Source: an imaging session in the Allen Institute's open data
# A motor cortex neuron that was meant to fetch water fired hardest when the mouse licked

A thirsty mouse could bring a water spout to its mouth by activating one neuron in its motor cortex. It collected water on 120 of 129 trials, which looks like mastery. Yet the neuron was nearly silent for most of each journey. It often burst when the spout was pulled away before a trial, and again when the tongue went out to meet it. In between, the spout mostly crept forward on the cell's resting fluorescence.

The neuron turns out to belong to a small group of cells, scattered over hundreds of micrometres, that become active together when the mouse licks. This session shows what that group responds to, how it drove the machine, and how much it changed in 25 minutes.

## The circuit and the task

The cells are excitatory neurons in upper layer 2/3 of primary motor cortex, 122 µm deep, in a nine-month-old male mouse. Neurons in this layer receive sensory and thalamic input, excite one another, and feed the deeper cells that project to the brainstem and spinal cord. Here they carried a calcium indicator, GCaMP8s, concentrated in the cell body. Two-photon imaging followed 621 of them in a field of 1 by 0.5 mm. Activity is given as ΔF/F, the percentage rise in fluorescence above a cell's resting level.

One cell, the conditioned neuron, controlled the spout. It was chosen by the experimenters and was among the most active in the field. Each trial began with the spout withdrawing. About 0.75 s later a tone sounded, and the neuron's fluorescence above a fixed threshold then set the spout's forward speed. If the spout covered 7 mm within 10 s, a lick released water. After a reward, the next trial waited until the neuron's signal had dropped low. The gain between fluorescence and speed was cut slightly at trial 25 and substantially at trials 35, 108 and 116, ending at 28% of its starting value.

In published work with this task, mice improve within tens of trials. The conditioned neuron increases its activity more than most surrounding cells, and its bursts produce most of the spout's travel in the last second before reward (Daie et al., 2026, bioRxiv preprint). All the measurements below come from this one session, and the mouse's earlier training is unknown.

## The spout travelled while the neuron was quiet

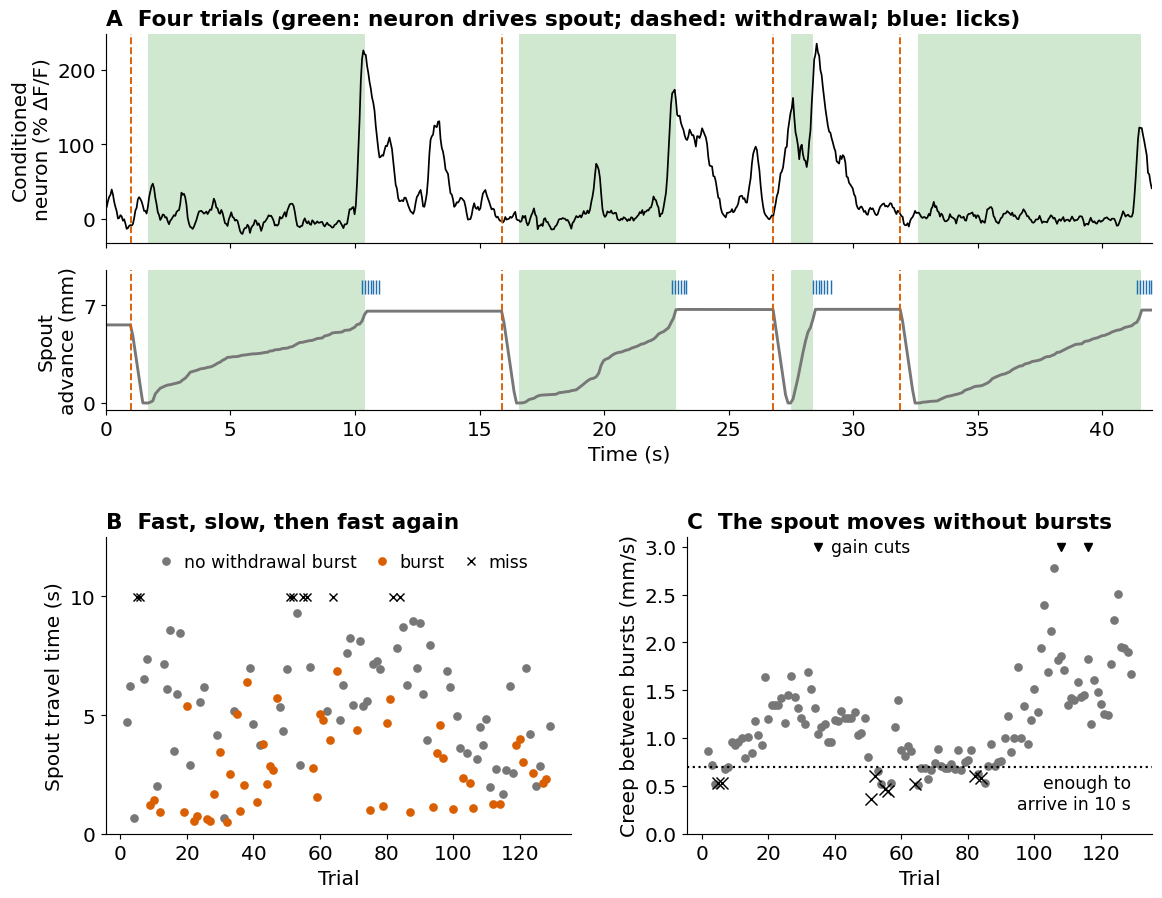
While the spout was approaching and the mouse was not yet licking, the conditioned neuron was detectably active only 7% of the time, and 4% once the first half second had passed. It was active for 17% of the waiting time between trials and 79% of the first second of licking. The rules exaggerate this contrast, since a burst ends a journey and prolongs a wait. But the task did not raise the cell's overall burst rate either. It burst about 15 times a minute in a short rest period beforehand and about 12 times a minute during the task. About half of the task bursts came with licking, a sixth with withdrawal, and more than a quarter between trials with no touch of the tongue.

The spout moved anyway, because the threshold lay close to the cell's resting brightness. Every upward flicker, including measurement noise, pushed the spout forward, and nothing pushed it back. This creep ran at a median of 1.05 mm/s, when 0.7 mm/s was enough to arrive in time. It accounts for an estimated 64% of all travel. All nine misses fell among the 26 trials in which creep was too slow, two of them just after the whole image abruptly dimmed.

The hit rate therefore says little about control. Had the trials started at random nearby moments, the same signal would have earned 115 to 124 rewards, with a median journey of 3.7 s. The real journeys took 4.5 s. Random starts do profit from bursts that accompany drinking, but the cell was clearly not concentrating its activity in the period when it counted.

Late in the session the journeys became fast again, despite the lower gain. The neuron's resting fluorescence had risen by 35%, against 18% in its neighbours and 13% in the typical cell. Much of that is probably optical drift, although steady low firing or accumulated calcium may contribute. The brighter cell moved the spout faster but also held up the next trial, once for 29 s. Rewards fell from 5.8 a minute in the first third of the trials to 4.6 in the middle third, when journeys were slowest. They stayed at 4.4 in the last third, as longer waits cancelled the faster journeys.

## The useful burst came before the tone

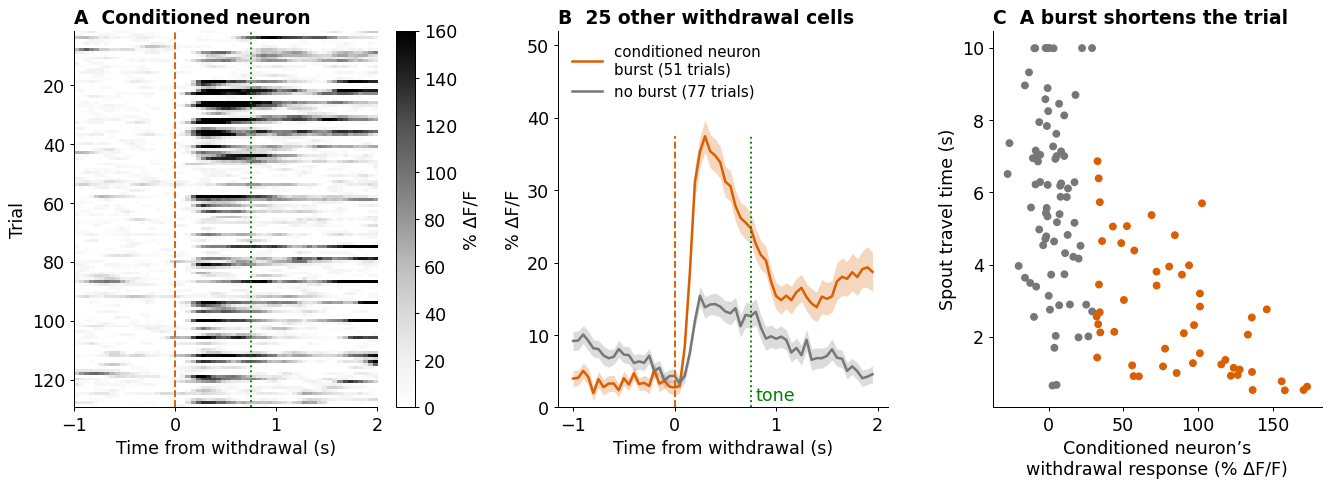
The neuron did have one way to make a trial fast. On 51 of 128 withdrawals it burst, meaning a rise of more than 30% ΔF/F. The burst reached half its height 170 ms after the spout began to leave and peaked at 300 ms, well before the tone. Starting from a quiet state, the cell burst after 41% of withdrawals, compared with 8% of similar moments during the wait and 3% of tones. It never burst on the nine withdrawals that followed a miss, when the spout usually left from farther away.

The burst was still under way when control of the spout was switched on. Those trials took a median of 2.3 s, against 6.1 s for the others, and none was a miss. They included 21 of the 25 journeys shorter than 2 s. The advantage held after allowing for creep and time in the session.

Withdrawal excited 27 cells in all, about 4% of the population, whereas almost none rose further after the tone. The withdrawal cells were strong or weak together. From trial to trial, the average response of 25 of them, all well separated from the conditioned neuron, tracked its response with a correlation of 0.79.

The tongue touched the spout during only one withdrawal, so this was not ordinary licking. The mouse probably did move, however. The brain twitched by about 0.9 µm on trials with a burst and 0.35 µm on trials without. The twitch is an unlikely optical source of the signal, since it ended as the burst peaked and the surrounding tissue brightened by only 5%. A plausible mechanism is that the sound or touch of the departing spout triggers a quick orofacial reaction, and these cells fire with it.

This response is also the best candidate for learning. In the conditioned neuron it grew from 17% ΔF/F in trials 2 to 20 to 73% in trials 21 to 40. Only one other cell of the 621 gained as much: the neuron's most closely correlated partner, which controlled nothing. Median travel time fell from 5.9 to 2.7 s. The conditioned neuron's activity in the last second before reward, which is where the published increase appears, did not grow over these trials.

The evidence has weaknesses. Creep also quickened during those trials, the other withdrawal cells strengthened too, from 15% to 24%, and the improvement did not last. After trial 40 the neuron's response averaged 31%. One guess is that reward briefly reinforced an existing reaction, which paid less well once the gain was cut. A passing rise in alertness would fit as well.

## The neuron belongs to a scattered licking group

Licking was the main event for this patch of cortex. In the first second of a rewarded lick bout, 89 cells (14%) rose reliably by more than 5% ΔF/F above their average level. That count may be generous: the brain shifted by about 4 µm with each bout, and nearly half of the responses, mostly weak ones, cannot be told apart from the shift. The conditioned neuron had the fourth largest rise. These lick cells included 19 of the 27 withdrawal cells, where chance would give about four.

They did not need water to respond. The first lick usually came with the spout about 1 mm short of its goal, and it preceded the water on 105 of 120 trials, typically by a quarter of a second. In 17 bouts that earned nothing, the conditioned neuron burst 12 times. The group's response to these mostly brief bouts was half its usual size, but the two long dry bouts drew a full response.

Little happened in advance of the act. On journeys longer than 3 s, the typical lick cell reached half its peak 0.1 s after the tongue's first contact. Seventeen cells got there before contact, none by more than 0.3 s. The conditioned neuron was among them, leading by about 50 ms. Since the tongue must set out before it touches, even these early cells may be accompanying the movement. In the middle of long journeys, no cell in the field was reliably 5% ΔF/F above its average, and those that fell as far below it were nearly all lick cells between bouts.

This suggests a loop running through the animal. Creep brings the spout almost within reach, the mouse starts to lick, the neuron bursts with the lick, and the burst pulls the spout the last millimetre. Such a burst accompanied the first lick on 65 of the 75 long rewarded journeys. It looks like a command to fetch water but may simply be part of the lick; the two begin too close together to prove which leads.

The neuron's partners were not its neighbours. Its five most closely correlated cells, with correlations of 0.45 to 0.67, lay 350 to 680 µm away, about as far as cells picked at random. None of the 56 cells within 100 µm exceeded 0.14, and a typical pair in the field had a correlation of 0.01. Cells more than 100 µm away predicted 58% of the variance in its activity in held-out stretches of the recording, and 41% even away from detected licking. Neither lick cells nor withdrawal cells were clustered more than chance would allow.

The likeliest explanation is a shared movement-related input that reaches a sparse subset of cells, perhaps reinforced by connections among them. Movement signals are known to be widespread in the mouse brain and especially strong in motor-associated regions (Wang et al., 2025, Nature Neuroscience). Correlations cannot separate shared input from local wiring. They do show that rewarding this one neuron meant rewarding a pattern that spanned most of the field.

## The licking group changed its membership

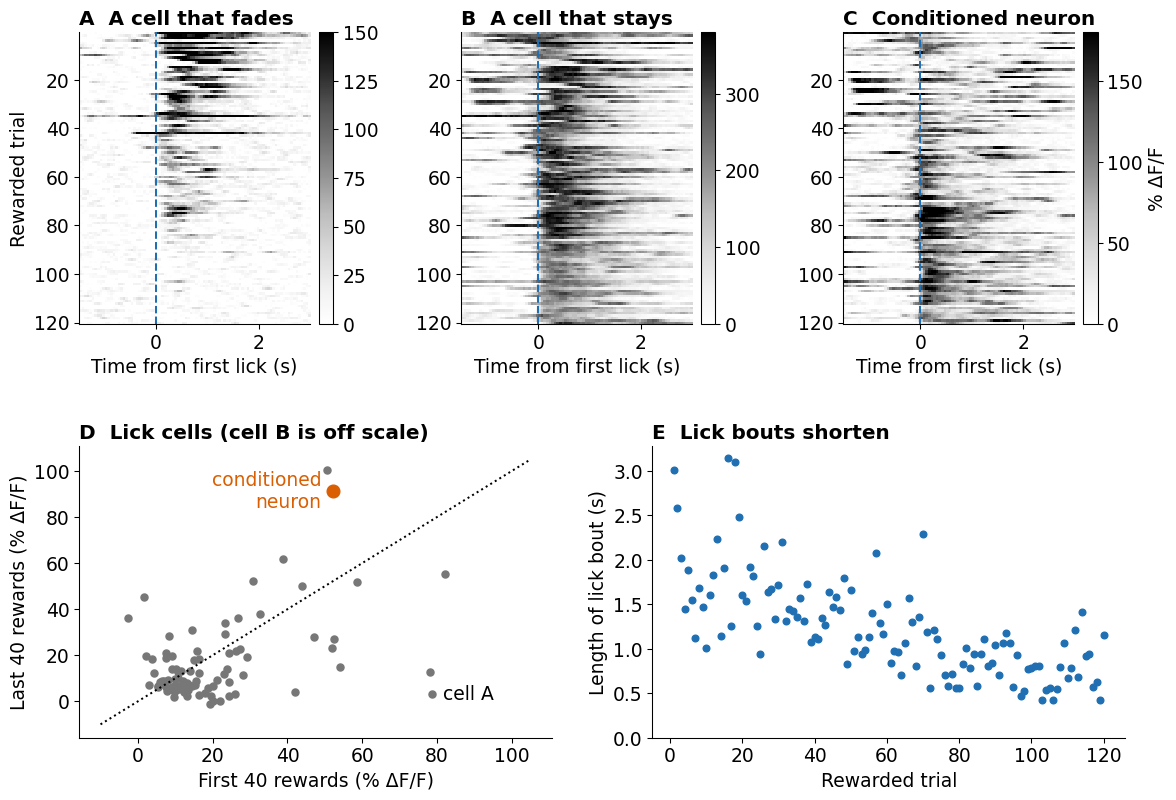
Between the first and last 40 rewards, the average lick cell's activity in the first second of licking fell only modestly, from 23% to 19% ΔF/F. Individual cells changed far more. Of the 89, 26 weakened significantly and 13 strengthened. Two of the strongest early cells nearly dropped out, going from 79% to 3% and from 78% to 13%. The conditioned neuron went from 52% to 91%.

The most powerful cell in the field barely took part in this exchange. It responded on 119 of 120 rewarded bouts, averaging 231% early and 198% late, and it was also the conditioned neuron's closest partner. Leaving that giant aside, the pattern of responses across cells was very repeatable within the early or the late period, with correlations of 0.90 and 0.97 between alternate trials. Between the two periods the correlation was only 0.46.

The conditioned neuron's growth was the third largest in the field, which might suggest that reward had singled it out. But the largest belonged to one of its partners, 610 µm away, which had no control over the spout. Reward may have strengthened part of the group together, or the change may have nothing to do with conditioning.

The image drifted slowly throughout, but loss of focus is an unlikely cause. The two fading cells stayed bright, and across the group the change in response was unrelated to the change in resting brightness. Behaviour did change: lick bouts halved in length, from 1.6 to 0.8 s, although the number of licks in the first second only slipped from nine to eight. After allowing for bout length, lick timing and spout distance, 16 cells still declined and 10 still grew. My guess is that waning thirst altered the vigour or posture of licking in ways a contact sensor misses, and that different cells serve eager and casual licking. Synaptic change within the cortex remains possible.

## Quiet cells and rare events

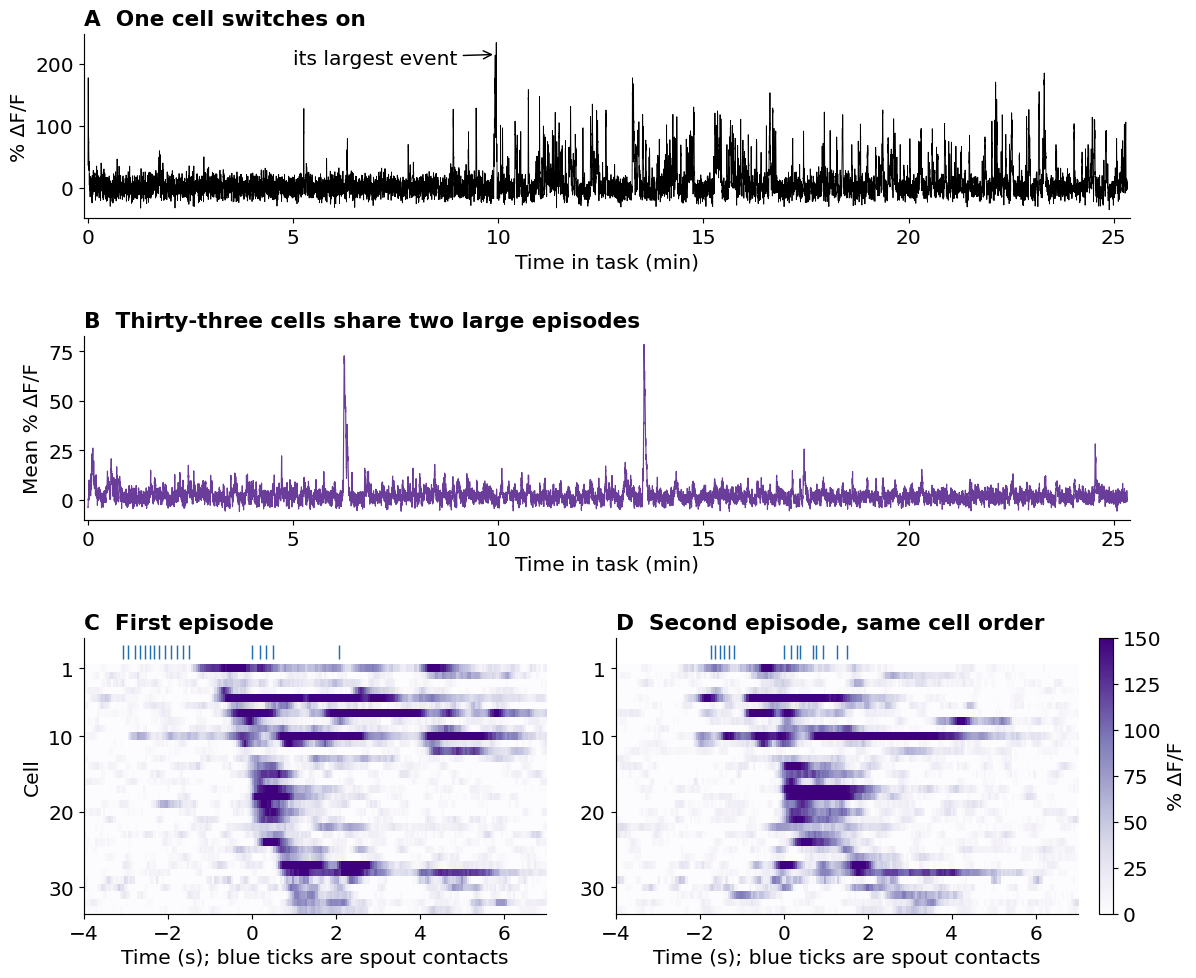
Most cells followed the task weakly at best. In 491 of the 621 (79%), no phase of the trial brought a reliable change as large as 5% ΔF/F; smaller changes were common but could reflect brain motion or the surrounding tissue. These cells were not silent: 455 of them produced at least five clear calcium transients. But their median was 15 transients in 25 minutes, against 69 for the task-related cells.

Two episodes hint at what some sparsely active cells are for. About six minutes into the task, shortly after a reward, 58 cells rose to levels they seldom otherwise reached, and stayed active for up to several seconds. Seven minutes later, 33 of the same cells did it again, in a broadly similar order (rank correlation 0.55). A typical stretch of the session recruited one of the 58, and no other recruited more than 21. Only four of the 33 were lick cells.

Both episodes coincided with irregular contacts on the spout, many lasting about 100 ms, when an ordinary lick lasted 43 ms. The mouse may have been grooming or touching the spout with a paw. That is a guess based on two events found after the fact. If it is right, cells that look idle in this task form a reproducible ensemble for an action the task seldom calls for.

The most unusual single cell switched on partway through the session. It produced 12 transients in the first ten minutes, including a large one at the very start. It then had its largest event, lasting 4.5 s, and produced 177 transients in the remaining fifteen minutes, a roughly tenfold rise in rate. None of its six nearest neighbours showed a comparable change. A brief shift in focus overlapped the event, but the activity persisted after the focus returned.

In the hippocampus, a prolonged burst driven by a dendritic plateau potential is thought to give a cell a new response almost at once (see Sumegi et al., 2025, eLife). This cell invites the comparison but fits it imperfectly. It had begun to stir in the minute before the large event. It did become a lick cell, going from 2% ΔF/F early to 45% late, but that response built up over many minutes. A lasting rise in excitability, or release from inhibition, would explain it at least as well.

## What the session suggests

In this mouse, upper layer 2/3 of motor cortex held a sparse, widely spread group of cells tied to licking, among a majority that fired rarely. The conditioned neuron was a prominent member of that group. Beyond its resting glow, it moved the spout mainly through two bursts it shared with the others. Each of them grew at some point in the session, as did the same responses in cells that controlled nothing. If the mouse learned anything here, it probably learned to lean on reactions it already had. With a task that creep alone could usually complete, it had little need to do more.

